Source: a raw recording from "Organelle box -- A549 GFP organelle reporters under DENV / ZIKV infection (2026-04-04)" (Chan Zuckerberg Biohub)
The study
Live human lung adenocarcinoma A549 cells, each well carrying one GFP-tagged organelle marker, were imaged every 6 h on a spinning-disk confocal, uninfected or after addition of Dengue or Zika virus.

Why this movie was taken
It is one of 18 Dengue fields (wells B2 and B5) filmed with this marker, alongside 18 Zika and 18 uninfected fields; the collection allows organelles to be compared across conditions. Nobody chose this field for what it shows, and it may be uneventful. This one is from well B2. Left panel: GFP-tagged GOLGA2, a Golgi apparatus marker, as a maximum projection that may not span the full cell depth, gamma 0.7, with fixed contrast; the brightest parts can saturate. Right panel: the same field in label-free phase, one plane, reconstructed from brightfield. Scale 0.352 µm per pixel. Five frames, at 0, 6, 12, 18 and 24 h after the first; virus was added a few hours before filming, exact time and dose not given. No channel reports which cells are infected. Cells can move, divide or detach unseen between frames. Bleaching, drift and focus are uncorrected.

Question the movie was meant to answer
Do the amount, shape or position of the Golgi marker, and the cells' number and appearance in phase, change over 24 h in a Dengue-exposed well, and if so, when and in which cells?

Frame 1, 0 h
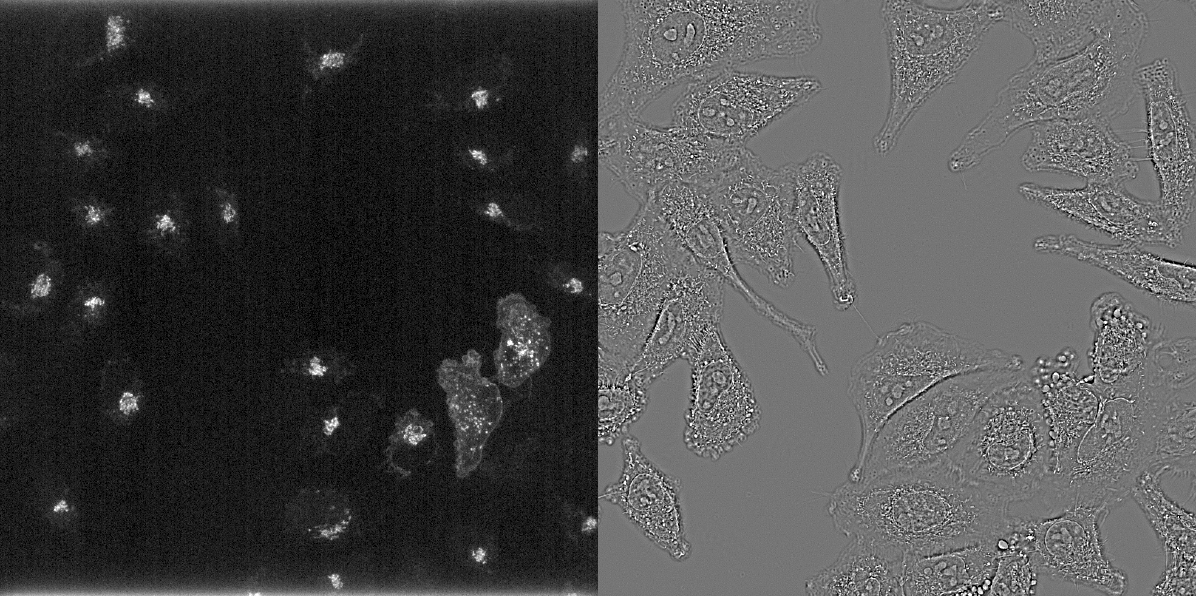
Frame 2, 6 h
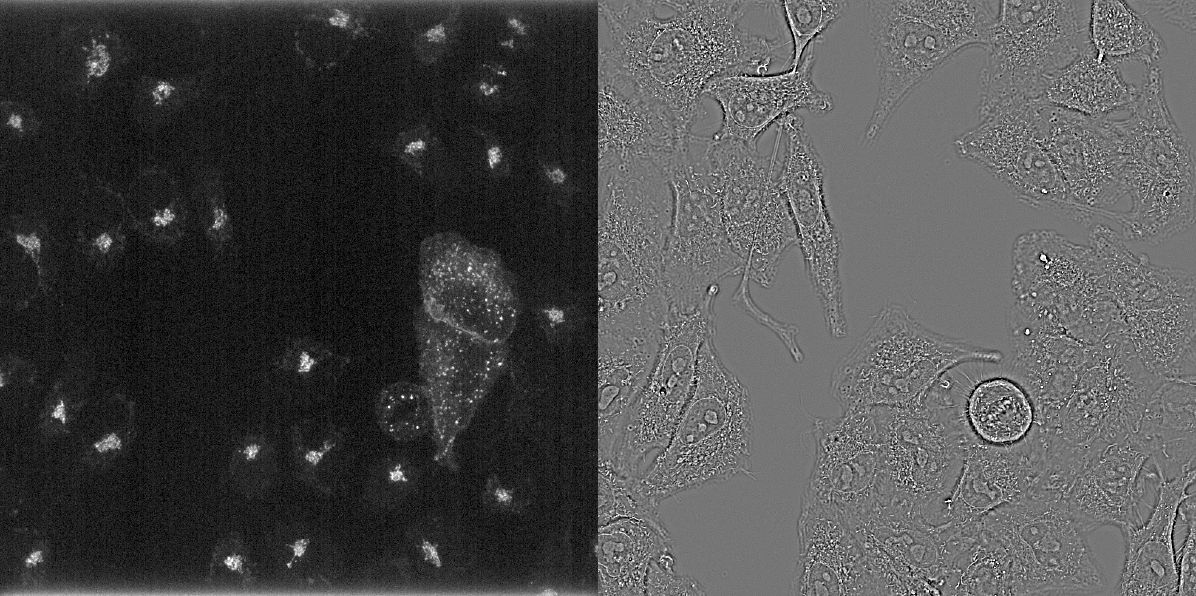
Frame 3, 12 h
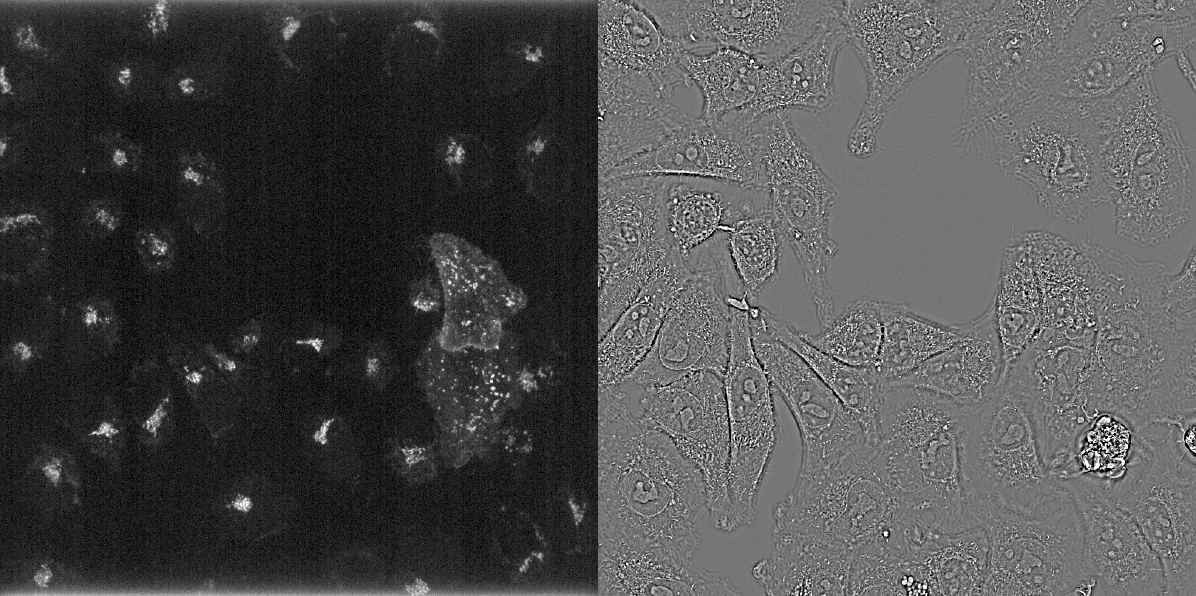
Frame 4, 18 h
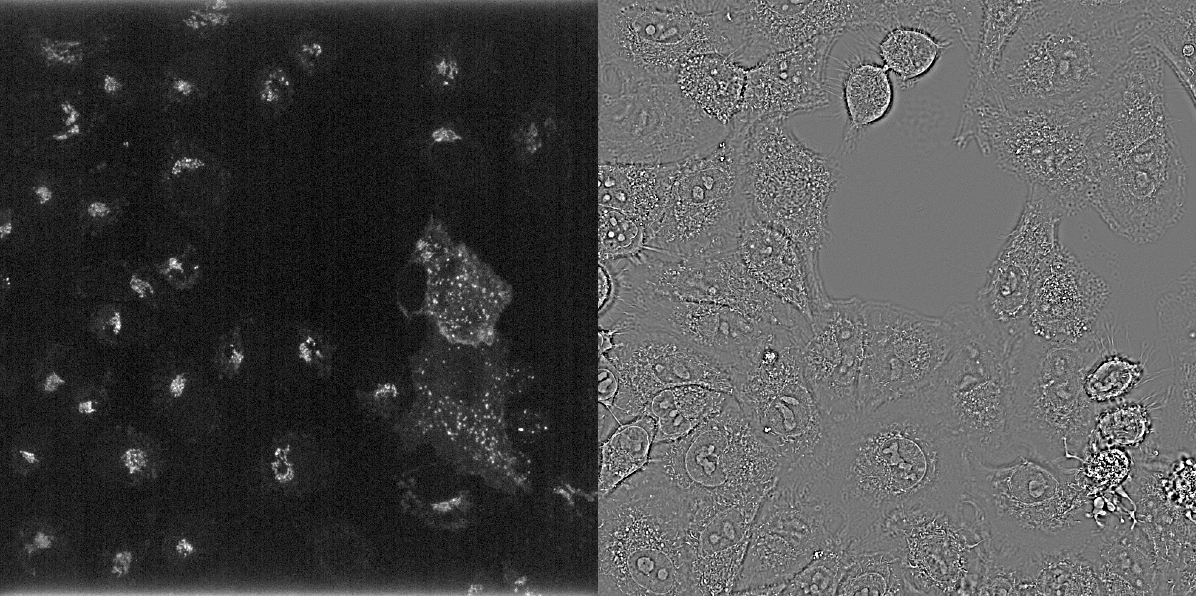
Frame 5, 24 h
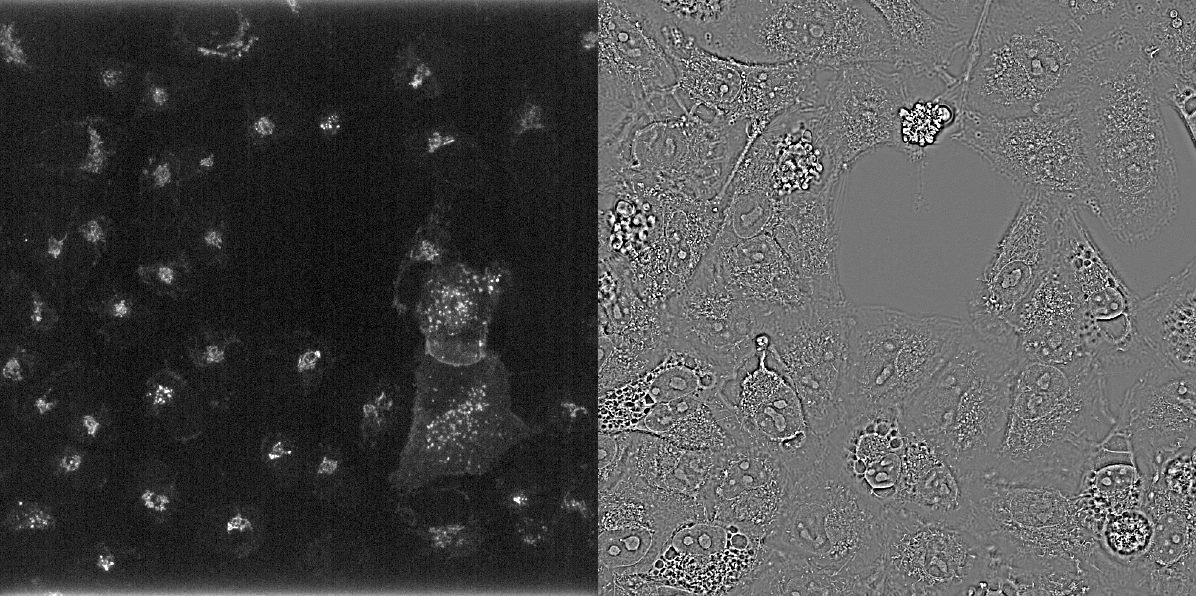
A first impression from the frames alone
GOLGA2 ribbon opens into loops, arcs and pieces but stays beside the nucleus. Seen: compact clusters dominate at 0 h and 6 h, while by 18 h about half are loops, arcs or pieces, and this persists at 24 h. The earlier comparison with three uninfected fields found far fewer. Established: published Dengue or NS1 work describes GM130 spreading through the cytoplasm. Here pericentrosomal positioning appears retained, so inference: stack-to-stack linking may fail while dynein-dependent gathering survives. The extent, about half the cells, could exceed the infected fraction if secreted NS1 or cytokines act on bystanders.

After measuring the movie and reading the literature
Golgi loosens in dengue-exposed cells by 18 hours
In three films from dengue-exposed wells, 52 of 100 Golgi clusters were loosened into arcs, loops or pieces at 18 h of filming, against 7 of 74 in two uninfected films; most stayed gathered in one place, and one Zika film showed the same loosening.

What is not tested comes first: nothing marks infected cells, centrosomes or viral membranes, cells were not tracked, and the GFP is a projection that may not span the cell. Cause and mechanism are inferred.

What is seen: at 0 h the Dengue-well cells mostly carry one compact GOLGA2 cluster (1/20 open in the main movie). At 18 h, 14/28 are open in the main movie and 52/100 across three Dengue fields in two wells, with 26/40 in one Zika field; two uninfected fields have 7/74. At 24 h the counts are 65/119, 23/38 and 13/78. Shuffled crops scored by eye agree: 15/24 late Dengue, 7/10 late Zika, 4/22 late uninfected. The claim covers these six fields only, and five wells are too few for well-level statistics.

Several measurements narrow it. At 12 h Dengue (31/97) is not clearly above controls (15/63), and single control fields reach 25-29% open at 0 or 12 h. Closed loops are rare by a strict hole score; most open Golgi are arcs, porous clusters or pieces. Dim and very large clusters differ less between conditions.

Could the imaging make it? Controls dim equally without opening, and saturation is negligible. But GFP texture sharpens only in virus fields, and added blur shrinks the gap without abolishing it. Flattening or unequal projected depth may contribute, and cannot be excluded.

Dying cells are present by 24 h and opening is somewhat commoner where phase is rough. It also occurs where phase is smooth: 57/117 late Dengue versus 12/137 uninfected. Stress before visible death remains possible.

Retained position is likely but less secure. The typical spread hardly changes, with a wider late tail than controls, and overlays show open Golgi beside nuclei. The segmentation splits distant fragments and drops faint ones, so it would understate scatter.

The nearest known result is Zika in fixed SNB19 cells at 24 h, where GM130 opens from one unit onto the core or surface of a perinuclear viroplasm. Dengue and Zika disperse GM130 in other cells at 48 h, and Zika fragments it in Huh7 cells and macrophages. What remains new is a live time course for Dengue in A549 beside controls. The bystander idea can be neither supported nor excluded: a broad range of late shapes fits partial infection or uneven response. The dataset has no paper.

Next test: fix at 12 and 18 h and stain for envelope, ER, GM130, pericentrin and cleaved caspase.

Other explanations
1. General cytopathic or pre-apoptotic stress (about 18%). For: dying, vacuolated cells appear by 24 h; open fraction rises from 0.42 to 0.60 with phase roughness. Against: smooth-textured cells show it too, main 20/36. Missing test: caspase stain; phase roughness is not a death assay.
2. Bystander effect of secreted NS1 or cytokines (about 8%). For: transfected NS1 alone makes GM130 diffuse in published cells. Late Dengue fill is broad, with many compact cells, which fits a mix of infected and uninfected cells but also an uneven bystander response. Missing test: infection stain, conditioned medium.
3. Focus, projection or cell flattening (about 6%). For: finer GFP texture only in virus fields; blur shrinks the gap. Against: gap persists after blur; controls dim as much yet stay compact. Unequal coverage of cell depth cannot be tested here.
4. Cell cycle or spreading (about 4%). For: large uninfected objects are 0.44 open, and a rounded post-mitotic pair is among the open cells. Against: size-matched gap; uninfected object counts also rise to about 40. Cycle arrest untested.
5. Well or plating effect (about 4%). Against: two Dengue, one Zika and two control wells agree; only five wells.
6. Reporter overexpression: two bright cells, scattered from 0 h, excluded.

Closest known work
Nearest: PMC8699624 (opened). Zika in SNB19 cells, fixed, 24 h: GM130 goes from a single unit to a more dispersed structure at the surface and/or core of a perinuclear viroplasm, in 100% of cells with mature viroplasms. Same: reorganisation while staying gathered near the nucleus. Differs: Golgi shown for Zika only (DENV-2 viroplasm in the Fig. 1 caption without Golgi), fixed, infected cells marked. The caption of Fig. 3g/g' suggests it shows this look; figure not seen.
PMC8648732 (opened): Dengue and Zika in Vero, BHK-21 and mosquito cells, fixed 48 h; GM130 pattern like monensin, fuzzy throughout the cytoplasm; NS1 suffices. Differs: scattered, later, other cells.
PMC7925091 (opened): Zika fragments the GM130 Golgi in Huh7 cells and U937 macrophages at 48 h, independent of NLRP3. Differs: virus, cells, time.
PMC10754076 (opened): flavivirus gathers ER into perinuclear compartments; Golgi not the finding in the passages read.
PMC13288479 (opened, no match for Golgi or GM130; abstract): one-sided perinuclear viral vesicle clusters, including A549.
PMC7381349 (opened): passages read show mitochondria, nuclei and lipid droplets in Zika, no Golgi result.
What is left as new: live 6-hourly counts for Dengue in A549 beside controls.

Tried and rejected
Radius of gyration and cluster area separate conditions poorly; compactness of the bright part does. The hole score found few closed rings. The first phase-roughness bins were empty through a bad range and were redone; the cut-off of 42 for smooth texture was set after seeing the distribution. An earlier version of this report said onset by 12 h; dropped, since the 12 h counts overlap controls. Folders other4 and other10 appeared; I used only the five movies I opened. No single-cell tracking (6 h steps, moving cells) and no nuclear segmentation.

